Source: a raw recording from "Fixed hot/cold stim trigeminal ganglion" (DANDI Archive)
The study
Larval zebrafish were imaged by two-photon microscopy while flowing water was warmed and cooled in a fixed sequence, to study responses to hot and cold. The trigeminal ganglion holds the somatosensory neurons of the head; the description also names the lateral hypothalamus.

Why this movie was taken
It is one of many recordings, with several planes per fish, and was not chosen for what it shows. Fish 59, 6 days post fertilisation, nac -/-; Elavl3-H2B:GCaMP6s; one plane (index 1) aimed at the trigeminal ganglion, possibly including neighbouring brain and ganglia. Nuclear GCaMP6s brightens as calcium rises. 'vglut' in the file name may mean a second label. Single greyscale panel, 0-1073 s, 198 frames, 5.4 s averaged per frame, so fast events are blurred; 0.434 µm per pixel, smoothed, fixed contrast, no motion or bleaching correction. Sideways or depth shifts can mimic activity. Orientation is uncertain. Water temperature, roughly linear between points: 24.3 °C at 0 s, 23.6 at 45, 20.5 at 89, 23.5 at 117, 23.8 at 146, 27.6 at 176, 27.5 at 206, 30.2 at 229, 29.8 at 322, 28.4 at 349, 20.7 at 431, 19.4 at 510, 23.5 at 557, 24.6 at 638, 28.9 at 673, 29.5 at 737, 28.6 at 774, 25.2 at 824, 23.9 at 884, 20.6 at 931, 19.4 at 981, 24.5 at 1011, 26.3 at 1037, 25.1 at 1062, 26.6 at 1073.

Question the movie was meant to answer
Does nuclear calcium fluorescence in cells of this plane change with water temperature, and if so where and when?

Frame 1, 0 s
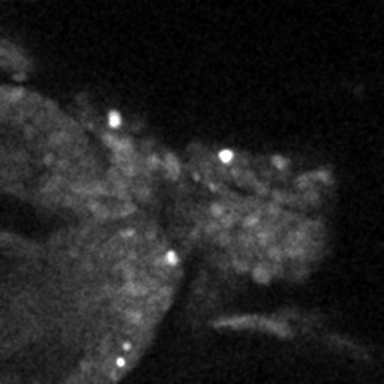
The tissue here is most likely larval brain lying beside a compact cranial ganglion. A broad field of faint, packed nuclei ends at a dark cleft, and beyond it sits a lobed cluster of larger, rounder nuclei, probably trigeminal neurons, though the uncertain orientation leaves room for a neighbouring ganglion.

Trigeminal somatosensory neurons send one branch into the skin of the head and another into the hindbrain. In other work, heat opens channels such as TRPV1 in some of these endings, and larval trigeminal cells include types that rise with warming and types that rise with cooling. Spiking lets calcium in through voltage-gated channels; it reaches the nucleus, where H2B-tethered GCaMP6s brightens and then fades over several seconds. The warming and cooling ramps, each run more than once, will test which cells follow temperature, its rate of change, or neither.

At 24.3 °C, before the first cooling, most nuclei in both tissues are dim, consistent with low resting calcium. A handful are very bright: one at the ganglion's outer edge, one on the brain margin facing the cleft, and a few elsewhere along the tissue borders. These could be spontaneously active neurons, but high expression, unhealthy calcium-loaded cells or a second label would look the same in one frame.

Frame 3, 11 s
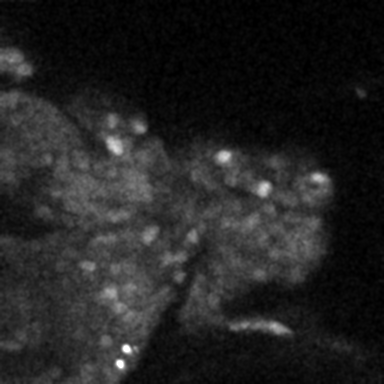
The fish has most likely shifted in depth, so the plane now cuts a different layer of cells, and little here can be read as neural activity. Water has cooled by only about 0.2 °C, too little to expect a broad thermal response. Yet the whole tissue changes together: the brain's dark spaces and the cleft take new outlines, the thin band beside the ganglion shortens and sharpens, and different nuclei come into view in both tissues.

The bright nucleus on the brain margin largely vanishes by 5 s, while one deeper in the ganglion appears fully bright, then dims slightly by 11 s. Spiking could raise nuclear calcium that fast, but with the surroundings changing too, the second is probably a cell moving through focus. Near-complete loss within one frame would be abrupt for H2B-GCaMP6s.

Two small, intense spots at the brain's edge persist through the shift, so they may be steadily calcium-loaded cells, a second label or autofluorescence rather than briefly firing neurons.

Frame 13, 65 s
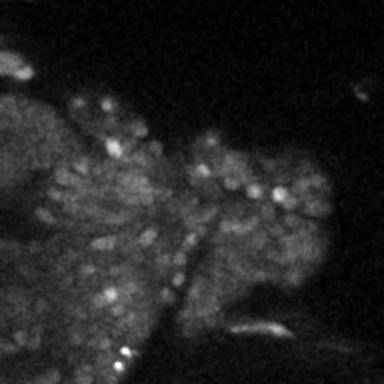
Several neurons in the ganglion's upper lobe probably raise their calcium as cooling steepens, which makes them the first candidates for cold responses. From 22 s the cleft and brain-edge nuclei hold position much better, and the upper lobe settles to a dim baseline by 27 s. At 65 s, with the water near 22 °C and falling, about four of its nuclei are bright. At least one of these was already visible as a dim nucleus at 49 and 54 s, which argues against a new cell entering focus. Two nuclei in the small cluster on the brain's upper margin also brighten, while the lower lobe and most of the brain do not.

Isolated flashes at 27 s on that margin, at 33 s in two adjoining lower-lobe cells and at 38 s in the upper lobe, all before the steep drop, show that cells also fire spontaneously, so one episode cannot prove cold tuning.

The nucleus I attributed to focus may have been active after all, since it faded by 27 s in a way that fits GCaMP decay.

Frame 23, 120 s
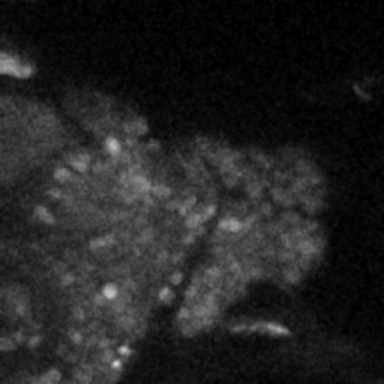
Cooling probably drives a group of neurons in the ganglion's upper lobe, which strengthens their cold candidacy. They join in turn: the outermost and the one nearest the brain are bright from about 65 s, a cell between them strengthens from 76 s, and two more fill in by 87 s, when at least five shine together in a row just before the 20.5 °C minimum. By 103 s, with rewarming to about 22 °C, all are near baseline. Cells along the cleft hold their positions until then, so falling calcium explains this better than lost focus. In the upper brain-margin cluster, one nucleus brightens and fades on the same schedule, but the brighter one persists, making it a weaker cold candidate.

During rewarming, two adjoining lower-lobe neurons light up at 103-109 s, one brightening as the other dims slightly, and both are gone by 114 s. Cells in the same place flashed at 33 s in nearly steady water, so spontaneous firing or a non-thermal input fits at least as well as warming or cold release. A nucleus beside the brain's dark space also flares.

Between 103 and 120 s the plane shifts again, dimming the steady spots at the brain's edge, so these last signals' disappearance is not a reliable measure of decay.

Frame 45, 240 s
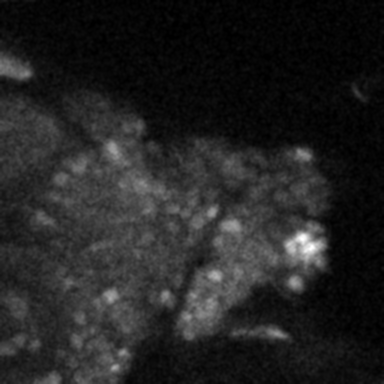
Warming probably drives a compact group of neurons at the outer tip of the ganglion's lower lobe, now the strongest warmth candidates, but they fire in synchronous volleys rather than following temperature smoothly. Their nuclei are dim at 152 s, glow faintly at 158 s (about 25.3 °C), strengthen together until 174 s as the first ramp ends, then fall nearly to baseline in a single frame by 180 s and stay weak while the water holds near 27.5 °C. In the second ramp the whole group, with a separate neuron on the edge, flashes at 212 s, is dim at 218 s, bright at 223 s, dim at 229 s and bright at 234-240 s, near 30 °C. The rest of the lobe keeps its pattern through these steps, so bursts of calcium are likelier than focus changes. Small heat pulses or mechanosensory input from the fish's own movement could set their common timing. In other work, TRPV1 mediates zebrafish responses to heat of about 28-35 °C [PMC8857925]; these cells start lower.

One upper-lobe neuron flashes at 185-191 s on the steady plateau, and one at its outer edge lights by 229 s. Lower-lobe nuclei along the cleft look brighter from 180 s, but much of that gain came with the plane shift before warming began, so depth probably explains it. The brain shows no matching rise.

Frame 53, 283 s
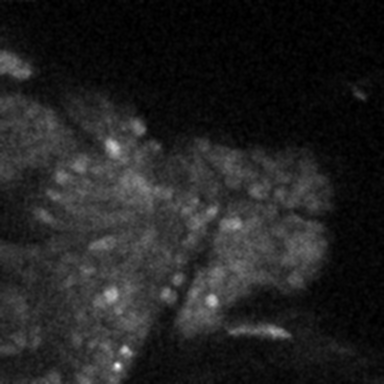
The outer-tip neurons probably signal heat in brief shared bursts rather than continuously. While the water stays near 30 °C, the group goes nearly dark at 245 s, partly relights together at 251 s and again at 261 s, and is weak or dim in between and at 283 s. Each burst is smaller than the one at 240 s, which supports adaptation and makes a simple readout of absolute temperature less likely. The shared timing without a known temperature step suggests a common drive, perhaps small thermal fluctuations or mechanical stimulation if the fish moved. The one-frame falls are fast for nuclear GCaMP6s, but the rest of the lower lobe looks unchanged across them and isolated upper-lobe cells have faded as quickly, so a focus change is not needed to explain them.

Single cells fire out of step with this group: one upper-lobe neuron at 256-261 s, then a nucleus on the brain's upper margin at 267 s. A neuron near the lower lobe's base brightens at 256 s and again at 283 s. These look spontaneous or separately driven, though slow drift, which reveals an extra nucleus beside the cleft, weakens single-cell readings. The brain still shows no broad heat response.

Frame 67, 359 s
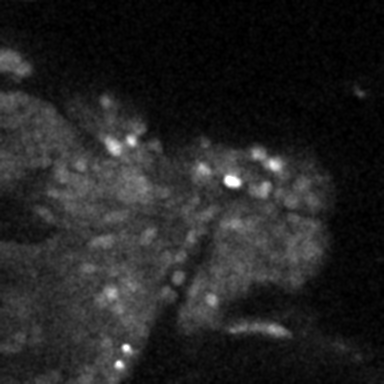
Cooling probably recruits the upper-lobe neurons again, and the response begins while the water is still warm. One outer-edge nucleus lights by 332 s, after a drop of only about 0.5 °C. A neighbour and a more central cell join at 349 s, near 28.4 °C, and by 359 s the central one is intense and at least two others have brightened. Apart from single-cell flashes, this lobe stayed dim when warming water held near 27.5 °C, so falling temperature, or cooling relative to an adapted level, explains the response better than a fixed cold threshold. The sensor is unknown: teleost fish lack TRPM8, a cool-activated channel of mammals [PMC8857925]. I cannot confirm that these are the same cells as in the first cooling.

The first cell lights while the tissue is steady, but the plane begins to move at about 345 s, so depth may inflate the later rises, including a new bright nucleus in the brain's upper-margin cluster.

The lower-lobe base neuron is bright from 289 to 316 s, in slowly drifting warm water, and fades by 321 s, just as the ramp starts, so its burst looks independent of that ramp. The outer-tip cells give only weak shared flickers, at 289 and 321 s.

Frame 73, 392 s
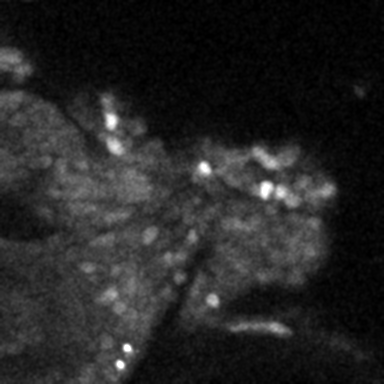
Steady cooling probably recruits upper-lobe neurons in relay, each over its own part of the ramp, from about 27.5 to 24.4 °C. The central neuron stays intense at 365 s, then fades by 381 s although the water keeps cooling. Meanwhile, the neuron nearest the brain strengthens to about 381 s and stays bright, and one farther out becomes intense from 376 s. By 392 s its neighbours and cells at the lobe's outer end join. The plane stops moving by about 375 s, and opposite changes in nearby cells argue against a simple focus shift. Staggered thresholds plus adaptation would fit. The first cooling also recruited cells in turn, but not in this order: the cell in the outermost position led then and is among the late ones now, so a fixed threshold for each cell looks unlikely if these are the same neurons.

One lower-lobe neuron flares by 365 s and is gone by 381 s while its surroundings hold still, so it looks spontaneous or only transiently driven. The base neuron glows again during cooling, so its firing remains hard to tie to temperature.

In the brain's upper-margin cluster, one nucleus fades by 370 s and another lights at 392 s, near the place of one active in the first cooling; most of the brain shows no clear cooling response.

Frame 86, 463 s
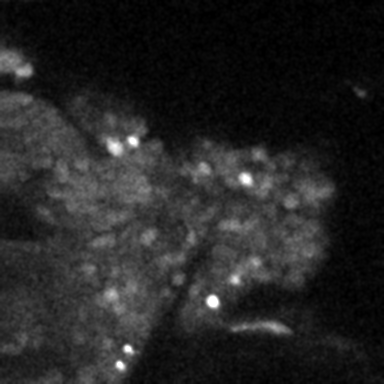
Upper-lobe neurons probably respond most strongly to falling temperature and adapt in part before cooling ends. More of their nuclei are bright together at 403 s, near 23.3 °C, than at 392 s, with cells at the lobe's outer end now included. Most weaken by 414-425 s although the water keeps falling. By 441 s, when it has nearly levelled at about 20.5 °C, roughly 40% of the lobe's rise remains, mainly in the neuron nearest the brain, which fades later than its neighbours. The lower lobe and brain hold their positions, so falling calcium fits better than lost focus, and adaptation speed may differ between cells.

A smaller set brightens at 452 s in almost steady cold: a cell beside that neuron, a central one and a pair at the outer end. By 463 s only the central cell strengthens. These could have lower thresholds or be firing spontaneously.

The brain's upper-margin cluster follows a similar course: one nucleus is intense at 398-403 s and weak by 414 s, and a second lights from 447 s. The lower-lobe base neuron dims at 436-441 s and rebounds by 447 s without a matching temperature step, so it looks independent. Two lower-lobe neurons flash at 463 s where a pair fired during the first rewarming, so they are probably real but not tuned to one direction of change.

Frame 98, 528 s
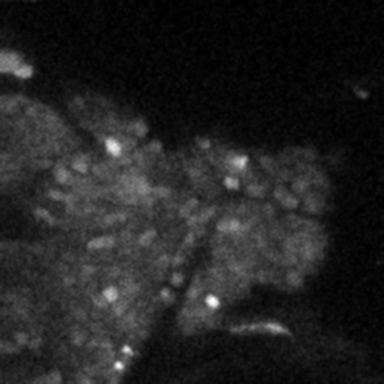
Neurons in the upper lobe probably fire in short, separate bursts in the cold rather than holding a steady cold signal. Water drifts only from about 20.2 to 19.4 °C, yet the central neuron drops out by 474 s and recovers partly at 485 s, and a neighbour farther out takes over at 496 s. By 507 s, at nearly the coldest point, the lobe is close to baseline, which supports adaptation. Gradual depth drift makes some of these handovers uncertain.

Two upper-lobe neurons then light at 528 s, after rewarming by about 1.5 °C, while the cleft and brain nuclei hold still. This is probably real activity that cooling cannot explain: spontaneous firing or a response to warming. The lobe is therefore likely a mixed population.

The lower-lobe pair is gone by 474 s, and the second brain-margin nucleus by 485 s, without a matching temperature step. The base neuron stays bright throughout, dimming slightly at the end. The outer-tip warmth candidates remain quiet in this early rewarming, and the brain shows no broad response.

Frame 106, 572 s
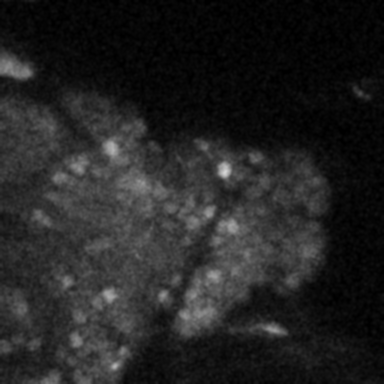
The imaging plane most likely shifts in depth between about 528 and 545 s, during steep rewarming from about 21.0 to 22.5 °C, so this interval gives no reliable test of warm responses across that step. The long-active base neuron and the firing upper-lobe neurons vanish together, just as the steady spots at the brain's edge dim and other nuclei emerge beside the cleft and in the lower lobe. The base neuron's loss therefore does not show that it stopped firing. The view returns to the arrangement seen after the first rewarming, so temperature may itself move the tissue or mount.

Before the shift is complete, a third upper-lobe neuron brightens at 534 s, adding to the activity during rewarming. Afterwards the tissue holds still: an outer-edge upper-lobe nucleus lights at 556 s, and one nearer the brain goes from faint at 566 s to intense at 572 s. Water has nearly levelled at 23.6 °C, so spontaneous firing or a delayed response to warming is likelier than cold drive.

The outer-tip warmth candidates stay weak, as expected below the roughly 25 °C of their first response. The newly visible lower-lobe nuclei hold steady, suggesting baseline fluorescence rather than a warming response.

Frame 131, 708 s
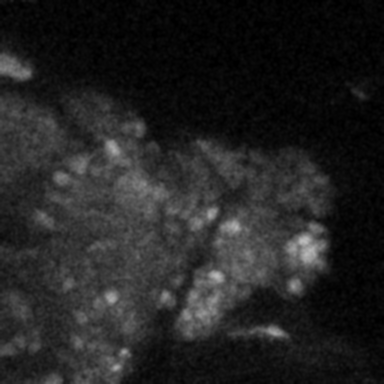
The outer-tip neurons of the lower lobe respond strongly to warming again, making them this plane's best-supported heat candidates. Their nuclei stay dim through slow warming to about 25.2 °C at 643 s, then light up together at 648 s (about 25.8 °C) with the separate edge neuron, stay bright to 659 s near 27 °C, and fall dark in one frame at 664 s although the water is still warming steeply. Weaker shared bursts follow at 675-686 s, near 29 °C, and a stronger one at 708 s after a dark spell from 692 s. Cleft and brain nuclei hold position at the onset, and the rest of the lobe barely changes as the group switches on and off, so focus is an unlikely cause. Warming through about 25-26 °C seems to start the firing, as in the first ramp; its stop-start timing needs adaptation and some shared drive, thermal or mechanical.

In the upper lobe, two neurons are bright at 577 s, two at the outer edge near the brain at 605-610 s, and all fade by 615 s. Another outer-edge neuron lights at 664 s and is intense at 686 s beside a newly bright neighbour; both dim by 692 s. They may signal the warming ramp, but spontaneous firing remains possible. A lower-lobe pair flashes at 621 s in almost steady water. Cleft-side lower-lobe nuclei brighten modestly with the changing plane, while the brain shows no broad heat response.

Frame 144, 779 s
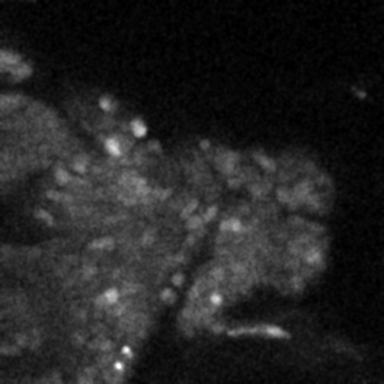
The outer-tip neurons probably adapt to sustained heat, though not to silence. Their nuclei and the separate edge neuron are bright at 708 s, near 29.2 °C, drop by 713 s, and give one weaker shared burst at 735 s, near the 29.5 °C maximum, before staying low as the water starts to cool. Nuclei along the cleft and the rest of the lobe keep their pattern across the 713 s loss, which favours a real fall in calcium. Bursts are thus largest while warm water is first rising and become sparse on the plateau, as they did near 30 °C earlier.

Single upper-lobe neurons brighten briefly at 719, 741 and 757 s, too scattered to follow temperature. By 779 s, early in cooling near 28.3 °C, this lobe has yet to show the strong recruitment seen in the previous cooling. A lower-lobe base neuron brightens at 719 s, fades by 757-768 s and is intense at 779 s, and another lower-lobe neuron flashes at 762 s where one had flared at 365 s. Nuclei in the brain's upper-margin cluster also brighten, one of them gradually from 757 s, but the brain's dark spaces and edge spots sharpen by 779 s, so depth drift may explain part of this.

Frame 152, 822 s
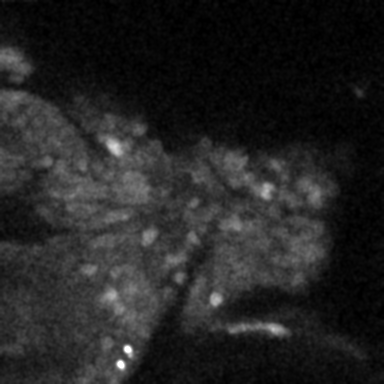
Cooling probably recruits upper-lobe neurons again, from the start of the ramp while the water is still warm. A central neuron brightens by 784 s, near 27.9 °C, and stays bright to 822 s, near 25.3 °C. A neuron nearer the brain peaks at 806 s and has largely faded by 822 s, when outer-end nuclei are modestly brighter. This repeats the relay pattern of the previous cooling and supports a response to falling temperature rather than a fixed cold threshold. The plane is moving from about 773 to 790 s, however, so the first cell's onset is less secure than the later exchange between cells. Fewer cells have joined so far, perhaps because this ramp is slower or the plane differs.

Most of the outer-tip group stays dim, but one nucleus beside it glows alone at about 784-806 s and fades by 817 s, so not every cell there belongs to the synchronous heat group. The lower-lobe base neuron peaks around 795-801 s, then dims as cooling continues, so it still does not follow temperature.

In the brain's upper-margin cluster, one nucleus is intense from 784 to 801 s and falls by 806-817 s, yet remains faintly visible beside a bright neighbour, which suggests real calcium decay. Slow drift still changes which brain nuclei are visible, and no broad brain response appears.

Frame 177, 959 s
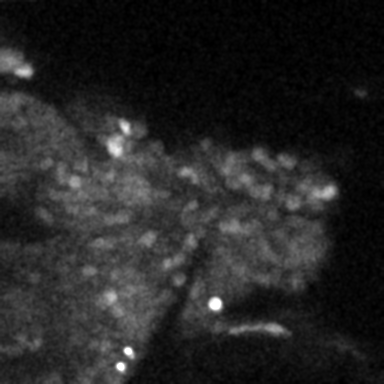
Upper-lobe neurons respond to cooling in changing combinations, and the steeper part of the ramp probably drives them harder. While cooling is slow (about 24.8 °C at 844 s, 24.3 °C at 866 s), the lobe's overall signal holds at a modest level: the central neuron fades, the outer-end cells become brighter at 844-866 s, and a cell nearer the brain lights from 871 s. As cooling steepens after 884 s, one outer-edge neuron brightens by 893 s, several inner ones by 904-915 s, and at 937 s, near 20.5 °C, one is intense beside bright neighbours and the lobe reaches its maximum. By 959 s, with cooling slowed again, these have dimmed while an outer-end pair brightens. The cleft nuclei hold position, favouring calcium changes over focus, though a temperature threshold plus adaptation remains possible.

The lower-lobe base neuron fades to a faint nucleus by 866 s and is intense at 937-959 s. It was also bright in the previous cold period, but its bursts in warm water still argue against simple cold tuning. A different lower-lobe neuron glows at about 909-950 s. The outer-tip heat candidates stay quiet.

At least four nuclei in the brain's upper-margin cluster are bright together at 866 s, during slow cooling, and two remain bright to 959 s. This cluster was also active in both earlier coolings, so some of its cells may be cold-driven, although others have flashed in warm water.

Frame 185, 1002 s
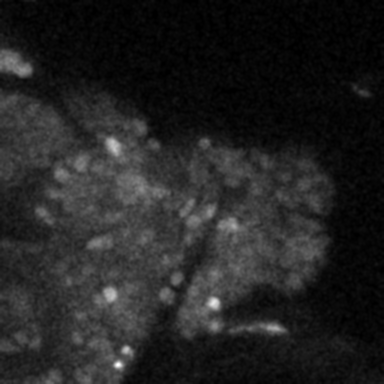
Upper-lobe neurons probably fall silent as cooling ends, which agrees with a response to falling temperature that adapts in steady cold. The outer-end pair dims sharply by 964 s, near 19.8 °C, while its surroundings hold still. The neighbours fade more gradually and are weak by 986 s, just after the 19.4 °C minimum. No upper-lobe cell flares clearly as rewarming steepens to about 22.5 °C, unlike in the previous rewarming.

The lower-lobe base neuron stays intense throughout the coldest stretch, shrinks slightly at 997 s and dims markedly at 1002 s. It also vanished during the previous rewarming, but depth drift again coincides: the edge spots dim and new nuclei emerge beside the cleft, in the brain and next to this neuron, as in both earlier rewarmings from the cold. Temperature may itself move the tissue or mount, so the repeat does not establish cold tuning.

In the brain's upper-margin cluster, one nucleus fades steadily from 964 s while its brighter neighbour persists. The outer-tip heat candidates stay quiet, as expected below about 25 °C.

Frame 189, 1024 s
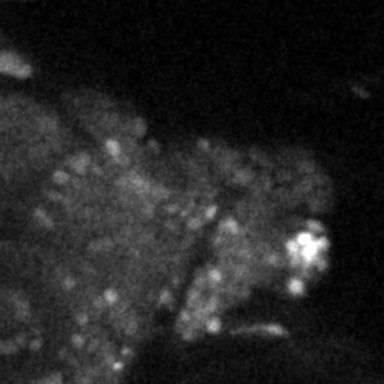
The outer-tip neurons of the lower lobe are most likely driven by warming through about 25 °C. The whole cluster is dim at 1008 s (about 23.8 °C), lights up together with the separate edge neuron by 1013 s (about 24.7 °C), holds at 1019 s and strengthens further by 1024 s near 25.9 °C. Nuclei along the cleft stay in place across the onset, so a synchronous rise in calcium is much likelier than a focus change, although a plane shift between 1019 and 1024 s may add to the last increase.

This ramp includes the steepest warming in the sequence, and it follows prolonged cold, yet the group stayed silent while the water rose fastest from 20.5 to nearly 24 °C. Earlier fast rewarming to about 23.5 °C had not fired it either, and its two previous rising-ramp onsets came near 25-26 °C. Rate alone is therefore not enough: a warm threshold, combined with recent temperature or with adaptation on the plateaus, fits better. Movement that becomes more frequent in warming water could also drive it.

The upper lobe stays quiet, which separates it from this group. The lower-lobe base neuron fades further by 1008 s and is hard to distinguish by 1024 s, though local texture also changes. The brain shows no broad response.

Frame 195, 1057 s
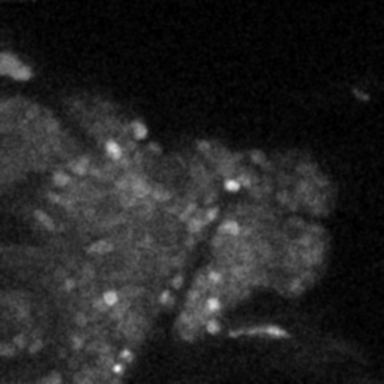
The outer-tip heat neurons probably stop firing as the warming ramp ends. The cluster and the separate edge neuron stay bright at 1029 s, already below their 1024 s maximum, then collapse together by 1035 s, with the water still near its 26.3 °C peak. The rest of the lower lobe looks the same before and after, so lost focus does not explain the collapse, and such one-frame switching has marked this group throughout. Their failure to recover in slight cooling fits a response to rising temperature, or a shared drive that has ceased.

In the upper lobe, a central neuron appears at 1051 s and is intense by 1057 s, after a drop of only about 1 °C. It lies where the central cell lit early in the second cooling, so recruitment by falling temperature is possible. A cell in the same place also flashed at 185 s in steady warm water, and the plane is moving back at this time, so spontaneous firing remains as likely.

A lower-lobe base neuron, perhaps the earlier one, strengthens from about 1051 s beside a slightly dimming neighbour. A brain upper-margin nucleus brightens abruptly at 1057 s, while most of the brain shows no matching rise.

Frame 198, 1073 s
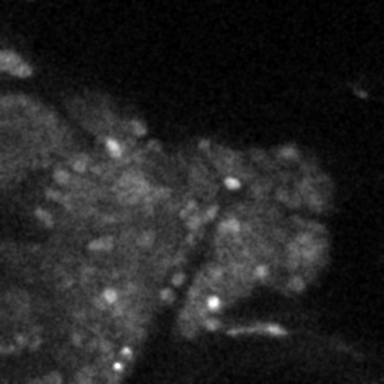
The central upper-lobe neuron keeps its nuclear calcium high although the water rewarms from 25.1 to 26.6 °C after 1062 s. It stays intense at 1068 s and dims only slightly by 1073 s, so a cooling explanation is weaker: slow reporter decay may account for part of this, but spontaneous or continuing firing is equally possible. A faint neighbour fades by 1068 s, as a briefly cold-driven cell might.

At 1073 s, one lower-lobe neuron and one on the upper lobe's outer edge brighten as the water warms, while nuclei along the cleft hold position. They may be warmth responses, but each rests on a single frame. The outer-tip heat group becomes at most slightly brighter, far short of its response near 1024 s.

The lower-lobe base neuron strengthens by 1062 s, before rewarming, and stays bright, again independent of temperature. One brain-margin nucleus peaks at 1062 s and then fades beside a steady neighbour, probably a brief local burst. The recording ends without a broad brain response.

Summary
Trigeminal somatosensory neurons carry skin temperature to the hindbrain, and their spiking raises the nuclear calcium that GCaMP6s reports. In this probable ganglion, two regions behaved differently. Upper-lobe neurons brightened in staggered order during cooling (65-93, 332-403, 784-822 and 893-937 s), twice starting while the water was still warm, and mostly faded as cooling slowed. Outer-tip neurons of the lower lobe fired as one synchronous group during warming (158-174, 212-240, 648-659 and 1013-1029 s). On each rise from 25 °C or below they started near 25-26 °C, not during fast warming below 24 °C. They switched on and off within single frames and gave only sparser bursts near 29-30 °C. Some upper-lobe cells fired without cooling (185-191 and 528-534 s), so that lobe is probably mixed. A lower-lobe base neuron changed without a consistent link to temperature. A small cluster on the brain's upper margin, perhaps a separate ganglion, had cells active in every cooling but others that flashed in warm water. The remaining neighbouring tissue, probably brain, showed no broad thermal response. The plane itself moved with temperature, between one view when warm and another when cold (steps near 105-120, 345-375, 530-545, 775-790 and 990-1024 s), so slow brightness changes between the two are unreliable.

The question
The movie answers partly: yes, nuclear calcium probably changes with temperature, mainly in two ganglion regions. The best warming evidence is the outer-tip group at 174, 212-240, 648-659 and 1013-1029 s, when the rest of the lobe largely kept its pattern as the group switched. The best cooling evidence is the upper lobe at 332-343, 376-441 and 893-937 s, when the plane was fairly steady and cells rose, fell or exchanged. The synchronous on-off firing leaves open that movement, not heat itself, drives the tip group: in another larva (fish 60) a similarly placed flickering group fired during warming but also during steep cooling. Temperature, its rate and adaptation cannot be fully separated, single cells cannot be followed reliably throughout, and a weak or sparse brain response cannot be excluded.

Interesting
1. Upper-lobe neurons responded in relay during cooling, but the order differed between ramps at matched positions: the outer cell led the first cooling and joined late in the second. Adaptation history or mixed inputs might explain this better than fixed thresholds. I am moderately sure of the staggering, less so of cell identity. Volumetric imaging with registration, and cooling steps from different starting temperatures and at different rates, would test this.

2. The warm-active neurons clustered at one tip and flickered together. They could share a subtype, a skin territory or a mechanosensory input triggered by swimming. I am confident of the grouping and synchrony, but not of the cause. Faster imaging with tail recording or paralysis, tracing the axons, and trpv1 mutants would help.

3. The lower-lobe base neuron stayed bright for long periods in both warm and cold water (289-316, 398-534, 937-1002 and 1062-1073 s). It could be spontaneously active or serve another modality. My confidence is low, because plane shifts affected its losses and its identity is uncertain. Constant-temperature recordings with touch stimuli and a calcium-independent nuclear label would test this.

